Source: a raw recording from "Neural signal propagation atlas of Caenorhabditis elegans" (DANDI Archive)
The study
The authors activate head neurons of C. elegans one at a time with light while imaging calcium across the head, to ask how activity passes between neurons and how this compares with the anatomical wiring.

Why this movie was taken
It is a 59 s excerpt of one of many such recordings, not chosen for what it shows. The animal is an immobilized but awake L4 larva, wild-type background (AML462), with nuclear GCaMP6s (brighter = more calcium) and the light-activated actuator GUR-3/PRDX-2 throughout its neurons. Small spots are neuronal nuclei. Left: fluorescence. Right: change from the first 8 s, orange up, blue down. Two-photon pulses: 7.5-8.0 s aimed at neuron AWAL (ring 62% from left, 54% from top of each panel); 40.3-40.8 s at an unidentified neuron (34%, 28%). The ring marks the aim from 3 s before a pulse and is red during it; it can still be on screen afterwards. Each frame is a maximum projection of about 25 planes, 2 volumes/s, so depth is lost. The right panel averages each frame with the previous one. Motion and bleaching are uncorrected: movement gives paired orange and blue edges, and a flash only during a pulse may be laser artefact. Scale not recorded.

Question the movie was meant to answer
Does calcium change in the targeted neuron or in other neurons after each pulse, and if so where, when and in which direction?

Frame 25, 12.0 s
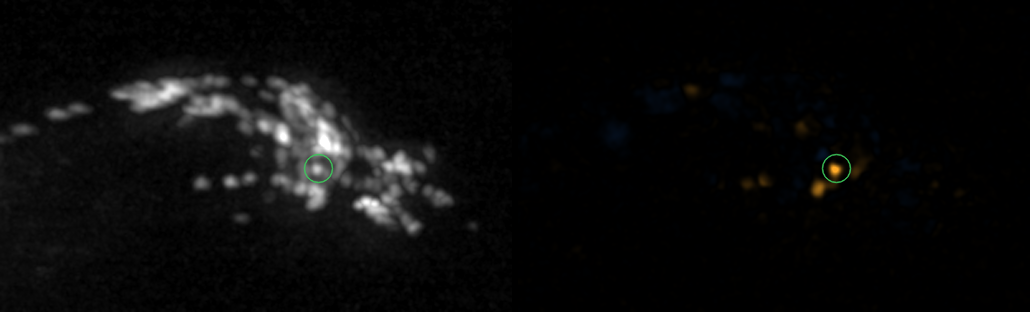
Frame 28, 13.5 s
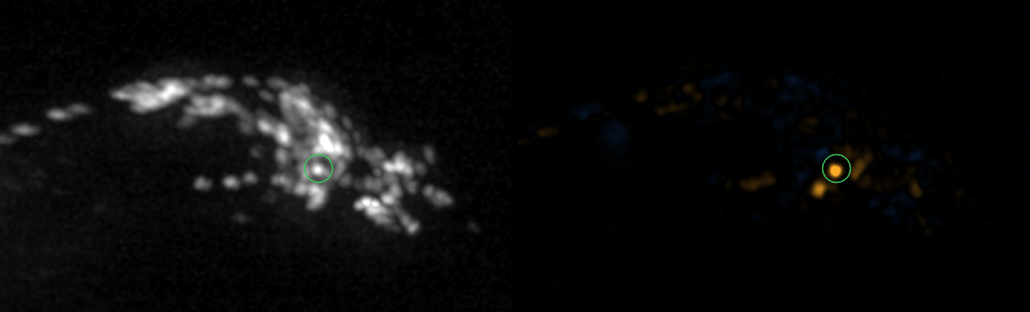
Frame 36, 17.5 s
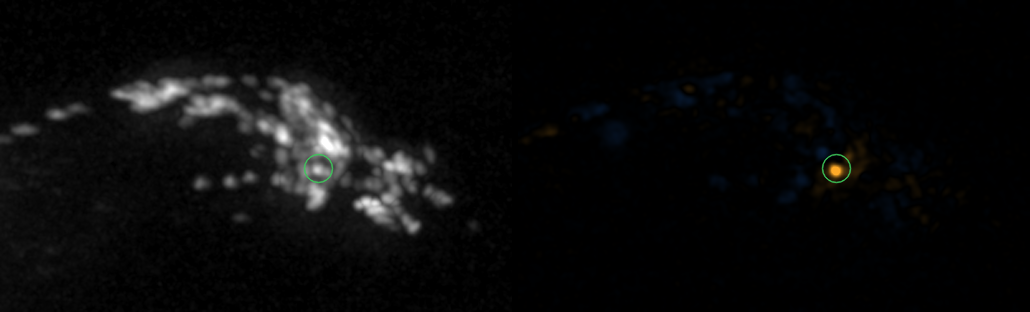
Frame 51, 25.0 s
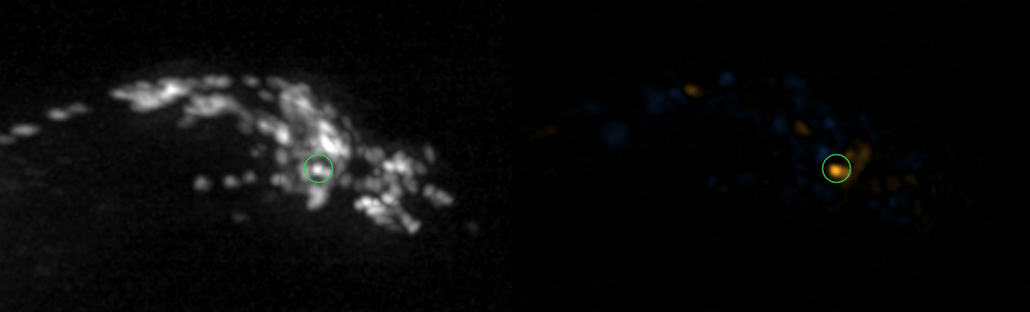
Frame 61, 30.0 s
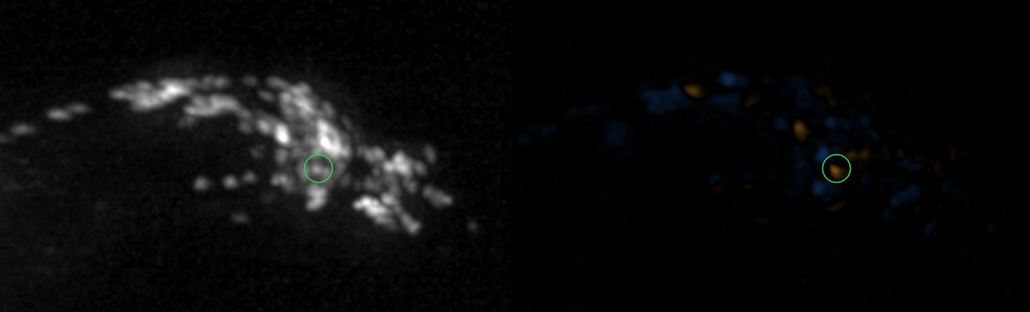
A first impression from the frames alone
A half-second pulse puts AWAL into a plateau of more than 25 s with a distinct ending. Seen: AWAL is near baseline at 9 s, clearly up by 10 s, highest near 14 s, still strong at 25-28 s, about 60% up at 34 s and lost by 37 s. A slow sag followed by a faster ending is not what simple exponential clearance after a brief input would give. Inference: AWAL may be held in a self-sustained depolarized state that then collapses. Alternatives are slow decay of GUR-3/PRDX-2 signalling with a threshold, or a depth shift exaggerating the last step. AWA neurons are known to fire calcium-mediated action potentials, so intrinsic regeneration is plausible.

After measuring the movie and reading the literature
Long AWAL response, not shown to be self-sustained
After a half-second light pulse the smell neuron AWAL stayed bright for about 20 seconds and then dimmed quickly, but three other neurons driven by the same light tool stayed bright about as long or longer, so a self-sustained state in AWAL is not shown, and why it ended quickly is open.

What cannot be tested comes first: this excerpt holds one AWAL pulse in one animal, none of the other five movies stimulates AWA, and nothing here measures voltage, varies pulse length or touches EGL-19.

The description survives measurement. AWAL is at baseline at 8.5 s, clearly up by 9.5-10 s and about threefold brighter near 14 s, so this is not a laser flash. The nucleus flickers, but most of the flicker is shared with distant nuclei and can be regressed out. The corrected trace halves gradually between 14 and 33 s, then falls from 0.9 to about zero by 37 s. Depth sensitivities of other nuclei predict +0.05 log units for that step; AWAL shows -0.75. The drop is real and local. "Plateau" is generous: before 32 s the trace fits a slow decay equally well. The break at 33 s also moves to 27.5 s in a longer window, and 15 of 50 unstimulated ROIs give shallow steepening falls, so AWAL's ending stands out by size and not by fit statistics.

The self-sustained interpretation is not supported. Among five first targets that clearly responded, four stayed above half-maximum for 19-32 s: AWAL 19, CEPDR 21, RIVL 32, an unidentified cell 19. AWBL lasted 8.5 s and unstimulated active cells about 11 s, so the indicator alone does not set the length; slow actuator drive with cell-specific handling is the simplest account. Odour-evoked AWA pulses are reported to last several tens of seconds, and GUR-3-evoked transients are said to resemble natural ones in rise and fall.

The ending has a feature the first reader did not use. At 32.0-33.5 s at least four unstimulated signals begin to rise, while five other ROIs dim over the same interval. I put 35% on AWAL's ending belonging to this change. That is inference from one event with loose timing. An intrinsic nonlinear decay is equally likely: RIVL also steepens late, though a second pulse in that movie complicates it, while CEPDR and the unidentified cell do not steepen. AWAL later sits below its pre-pulse level, but the annulus around it and the all-ROI median also sink somewhat, so active suppression is not shown.

The source paper treats stimulated-cell responses as variable and, in the passages read, does not describe AWAL's time course; its figures were unavailable. Motor feedback on sensory processing is known in another circuit; I found no report for AWA. What is left as new is a fast ending, seen once. Aligning all AWA stimulations in the dataset to such network changes would test it.

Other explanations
1. Nonlinear end of actuator signalling or calcium handling, network change coincidental: about 35%. For: RIVL, another cell, also steepens late (-0.041 to -0.085, dAIC 17). Against: CEPDR and the unidentified cell slow down late instead; RIVL's steepening is weak (dAIC 0.8) if fitted only to 43.5 s.
2. Self-sustained AWAL depolarisation that collapses: about 12%. For: local, fast ending that depth does not predict. Against: graded halving before it, lengths matched by 3 other cells, no test of voltage or all-or-none duration.
3. Overlapping neighbours falling in the projection: about 8%. The 8-11 px annulus goes +0.11 to -0.12 over the ending, the 2-px core +1.00 to -0.13: a minority share.
4. Depth shift or movement: about 5%. Predicted +0.05, observed -0.75. The fit across cells explains 23% of their change, so some slow shift or deformation is not excluded.
5. Laser or ring artefact: excluded for the response; the rise begins about 1 s after the pulse and the ring lies outside the ROI.
6. Bleaching: all-ROI median 0.95 at 28-33 s and 0.94 at 37.5-40 s; too small for the drop. It may add to the later below-baseline level (median 0.92).

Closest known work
Nearest opened: PMC6054637 (Itskovits 2018; passages). AWA pulses to diacetyl typically last several tens of seconds, rising sharply then decaying exponentially, described as cell autonomous; a constant step gives a single pulse back near basal after about 1 min. Same: AWA, comparable length. Differs: odour rather than direct drive; exponential rather than accelerating decay. Left as new: only the fast ending, seen once.
PMC11228852 (TWISP; opened, passages): GUR-3-dependent transients have GCaMP6s rise and fall times similar to natural odour responses; no AWA ending found.
PMC10632145 (source; opened, passages): same dataset; autoresponse variability in general.
PMC10617738 (opened, passages): turning neurons inhibit mechanosensory processing; same idea of motor feedback, different sense, cells and behavioural readout.
PMC8139836 (abstract only): motor corollary discharge in AIY, an interneuron.
PMC9120479, PMC7704255 (abstracts only): state that AWA fires calcium action potentials; no 25 s plateau. PMC6401061 (abstract only): EGL-19-dependent regenerative depolarisation in ASEL.
PMC13661047 (keyword opening returned only references; otherwise abstract only): sensory and motor clusters in whole-brain data.

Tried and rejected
Raw dips in the plateau (dF/F 2.0 to 0.8 within 1 s) looked like pulsing, but most of that flicker is shared with distant nuclei. In-plane tracking changed nothing during the response. One exponential, a free-floor exponential and a line fitted 14-40 s worse than a late break, but the break moved with the window and 15 of 50 unstimulated ROIs also gave shallow steepening falls, so dAIC alone is not evidence. Two phases within 14-32 s: not supported. Comparison ROIs in other movies were placed within 7 px of the ring by largest post-pulse rise, which favours responders. Second targets (FLPL, CEPVR, RMFL) were still high when the clips ended and cannot give a duration; RIMR was weak and RMFL looks display-saturated. RIVL is clipped in up to 37% of its ROI pixels, so its duration is approximate.

